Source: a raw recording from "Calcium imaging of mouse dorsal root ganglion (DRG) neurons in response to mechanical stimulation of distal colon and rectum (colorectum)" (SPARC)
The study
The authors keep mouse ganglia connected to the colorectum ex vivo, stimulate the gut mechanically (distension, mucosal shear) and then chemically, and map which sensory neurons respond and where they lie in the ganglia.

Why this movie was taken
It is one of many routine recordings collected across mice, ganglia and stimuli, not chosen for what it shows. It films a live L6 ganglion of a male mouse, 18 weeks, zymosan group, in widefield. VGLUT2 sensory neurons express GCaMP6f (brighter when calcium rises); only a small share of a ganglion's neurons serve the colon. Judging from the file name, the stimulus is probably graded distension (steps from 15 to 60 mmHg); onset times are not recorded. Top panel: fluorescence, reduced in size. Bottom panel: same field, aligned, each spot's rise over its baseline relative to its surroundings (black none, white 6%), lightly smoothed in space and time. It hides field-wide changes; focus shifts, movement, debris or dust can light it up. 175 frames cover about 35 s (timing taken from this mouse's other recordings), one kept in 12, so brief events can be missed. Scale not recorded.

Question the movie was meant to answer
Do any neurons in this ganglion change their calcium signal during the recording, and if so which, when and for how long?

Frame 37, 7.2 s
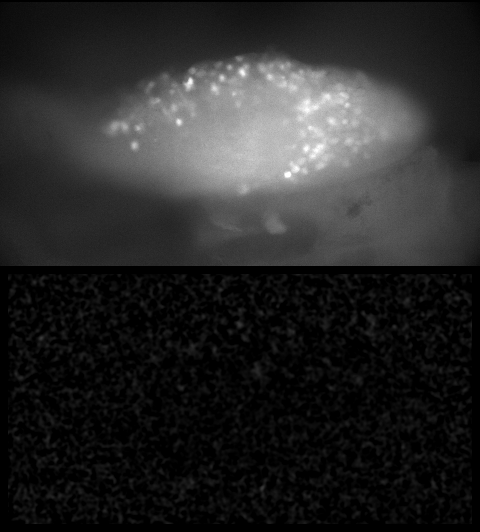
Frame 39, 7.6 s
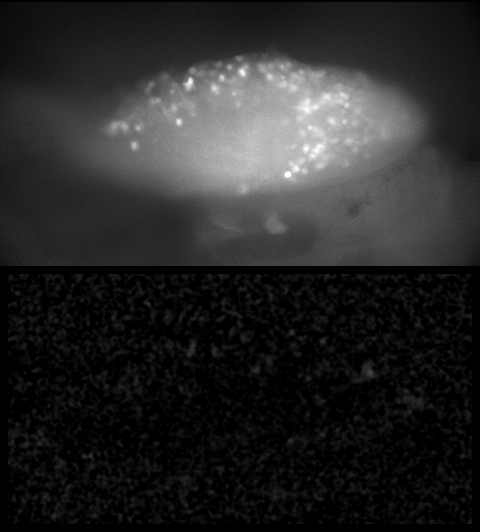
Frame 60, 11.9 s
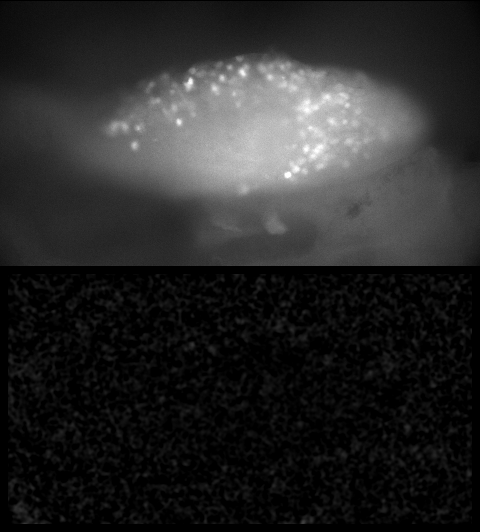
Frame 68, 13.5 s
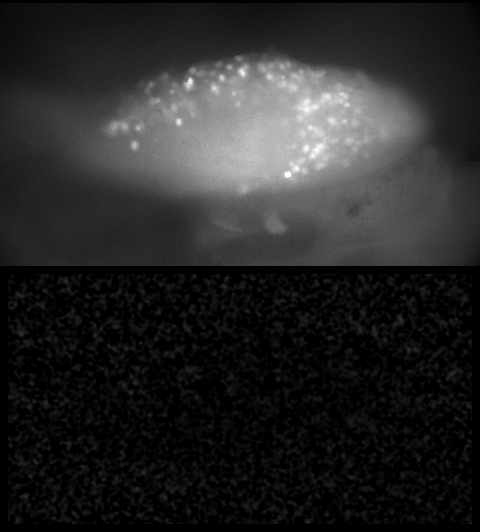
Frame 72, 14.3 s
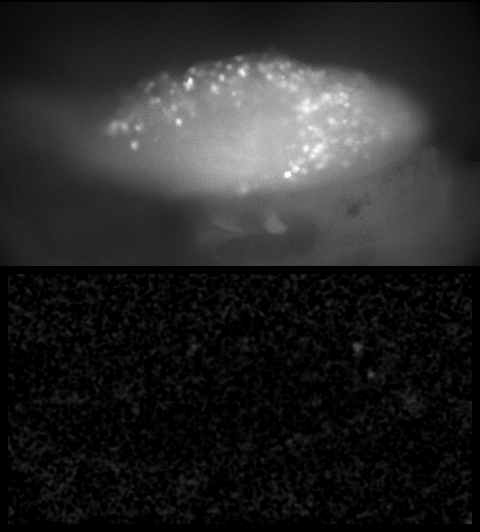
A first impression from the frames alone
One neuron's calcium response grows across the four dimming periods. The frames show small, one-second transients in the first two dimmed periods (near 8.3, 10.8, 14.5, 16.7 and 17.6 s). A larger, multi-peaked episode follows from 21.7 s, and the map saturates in the fourth period (27.6-28.2 s). Colonic stretch-sensitive afferents are known to fire more as pressure rises, so if each dimming marks a higher step (inference), this cell encodes intensity. It fires weakly at the low steps and strongly at the high ones, which suggests a low threshold with a wide range, perhaps sensitized by zymosan. Progressive sensitization by repetition, or ongoing bursting that happens to build up, would look similar.

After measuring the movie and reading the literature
Colon nerve cell answers hardest at last step
One nerve cell gave small calcium blips during the first dimmed periods and its largest signal in the fourth, in two of three recordings of its ganglion, as an ordinary stretch-sensing gut nerve would if the dimmings mark rising pressure, which was not recorded.

Two tests this claim needs cannot be run: there is no pressure trace, and no series with steps in another order. What follows is about one neuron.

The neuron is real. On the upper edge of the ganglion, it is silent for seven seconds, gives brief transients in the first two dimmed periods, a longer episode in the third and a sustained 12.8% rise in the fourth. The early transients outnumber those in all 313 random spots tested, and the fourth-period mean exceeds all 509 tested. The early step means alone would not have stood out.

The word "grows" is too strong. Less the level left from the previous step, mean rises are 2.2, 1.1, 3.0 and 5.5%. Early steps are alike; the last stands apart.

In a second distension recording of the same layer, the cell is again silent before the stimulus, small in the first three periods (3.9, 3.9, 4.2%) and large in the fourth (11.2%). In a recording of what is probably another focal plane it does nothing clear. So the jump is seen in two of three. Its restart from small makes a lasting build-up less likely, but sensitization within a series stays possible.

The dimming probably marks the valves: four blocks of 4.6-5.0 s match the laboratory's four 5-s pressure steps, and shear gives one long block. That is inference, and equal depth says nothing about pressure. The cell's jumps fall in dimmings only moderately more than chance once the stimulus has begun (p 0.04 here, 0.15 in the other series), and activity continues in the gaps.

Could processing have made it? One frame in twelve is kept, so brief spikes may be missed and transient counts are minimum values. The map clips, but the raw panel does not, and two different references agree. Light from the bright neighbour is too small, and that neighbour is silent in the second series.

The cell also responds to shear, with a peak as the flow dimming ends that pressure does not explain. Under the published scheme, cells answering all pressures and shear are muscular-mucosal.

The pattern is not general. Across five distension movies, 5 of 23 active site-recordings have a last step above 1.5 times every earlier one, and some sites decline. One of the five is in a saline mouse, so zymosan is not required; sensitization by it is untested.

Nearest opened paper: PMC6513768, with the same preparation, steps and cell class. What remains is one repeatable example with a step-like profile: ordinary, and of low interest.

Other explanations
1. Sensitization by step order within a series, about 20%. FOR: order and pressure are confounded. AGAINST: small again at the start of the other series; shear response wanes under continuous flow. Not excluded.
2. Bursting that builds up without distension, about 8%. FOR: activity in gaps and after the last dimming; moderate locking. AGAINST: silence before onset in 2 of 2 series; same last-step jump twice.
3. Calcium carry-over as main cause, about 4%. FOR: pre-step-4 level 3%. AGAINST: a 9.9% rise remains after subtraction.
4. Motion, focus, bleed or processing, about 3%. FOR: random spots reach 3% step means in steps 1-2. AGAINST: step 4 exceeds all 509 spots; points equidistant from neighbour B rise 1.4% at most; B is silent in Lyr1_2d while A jumps.
Sites that go the other way: F, tip side, declines 3.1, 2.9, 1.8, 1.6% and again 2.5, 2.1, 1.7, 1.7%; the site at x 337, y 114 of Lyr1_2d falls from 13.9 to 5.2 then 7.6%. These may be adapting cells, but they show that dimming order does not raise every response.

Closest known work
Nearest, PMC6513768 (opened in passages): same laboratory and preparation, 791 afferents, mostly L6, same four 5-s steps, 18.4% of L6 afferents muscular-mucosal; Figure 3B caption suggests graded-distension traces; says summed fluorescence above 4 Hz is a proxy for firing rate. Same: class, stimulus, signal. What is left as new: only that this one neuron's response is flat early and jumps at the last step, in two series. 
PMC7991386 (opened): protocol and classification paper, as above. 
PMC12362332, PMC4220011, PMC12401814: seen only as search openings, not opened. 
That colonic stretch afferents fire more as pressure rises is background knowledge here, not a citation I tested.

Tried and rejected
Saturated map values: replaced by raw-panel ratios, and checked with a whole-ganglion reference. Dimming depth as pressure: nearly equal. Progressive growth: rejected after pre-step subtraction. Neighbour B as a second example: 0.8 to 17.5% here, but silent in Lyr1_2d and high after the last dimming. Step means for steps 1-2 as evidence: rejected, within the random-spot spread. Dimming-locked jumps as strong proof: weakened by the shift test. Lyr2_2d at 0, 2 and 3 px offsets: no clear response. Not opened: L2 saline distension, Lyr2 shear and saline shear movies.

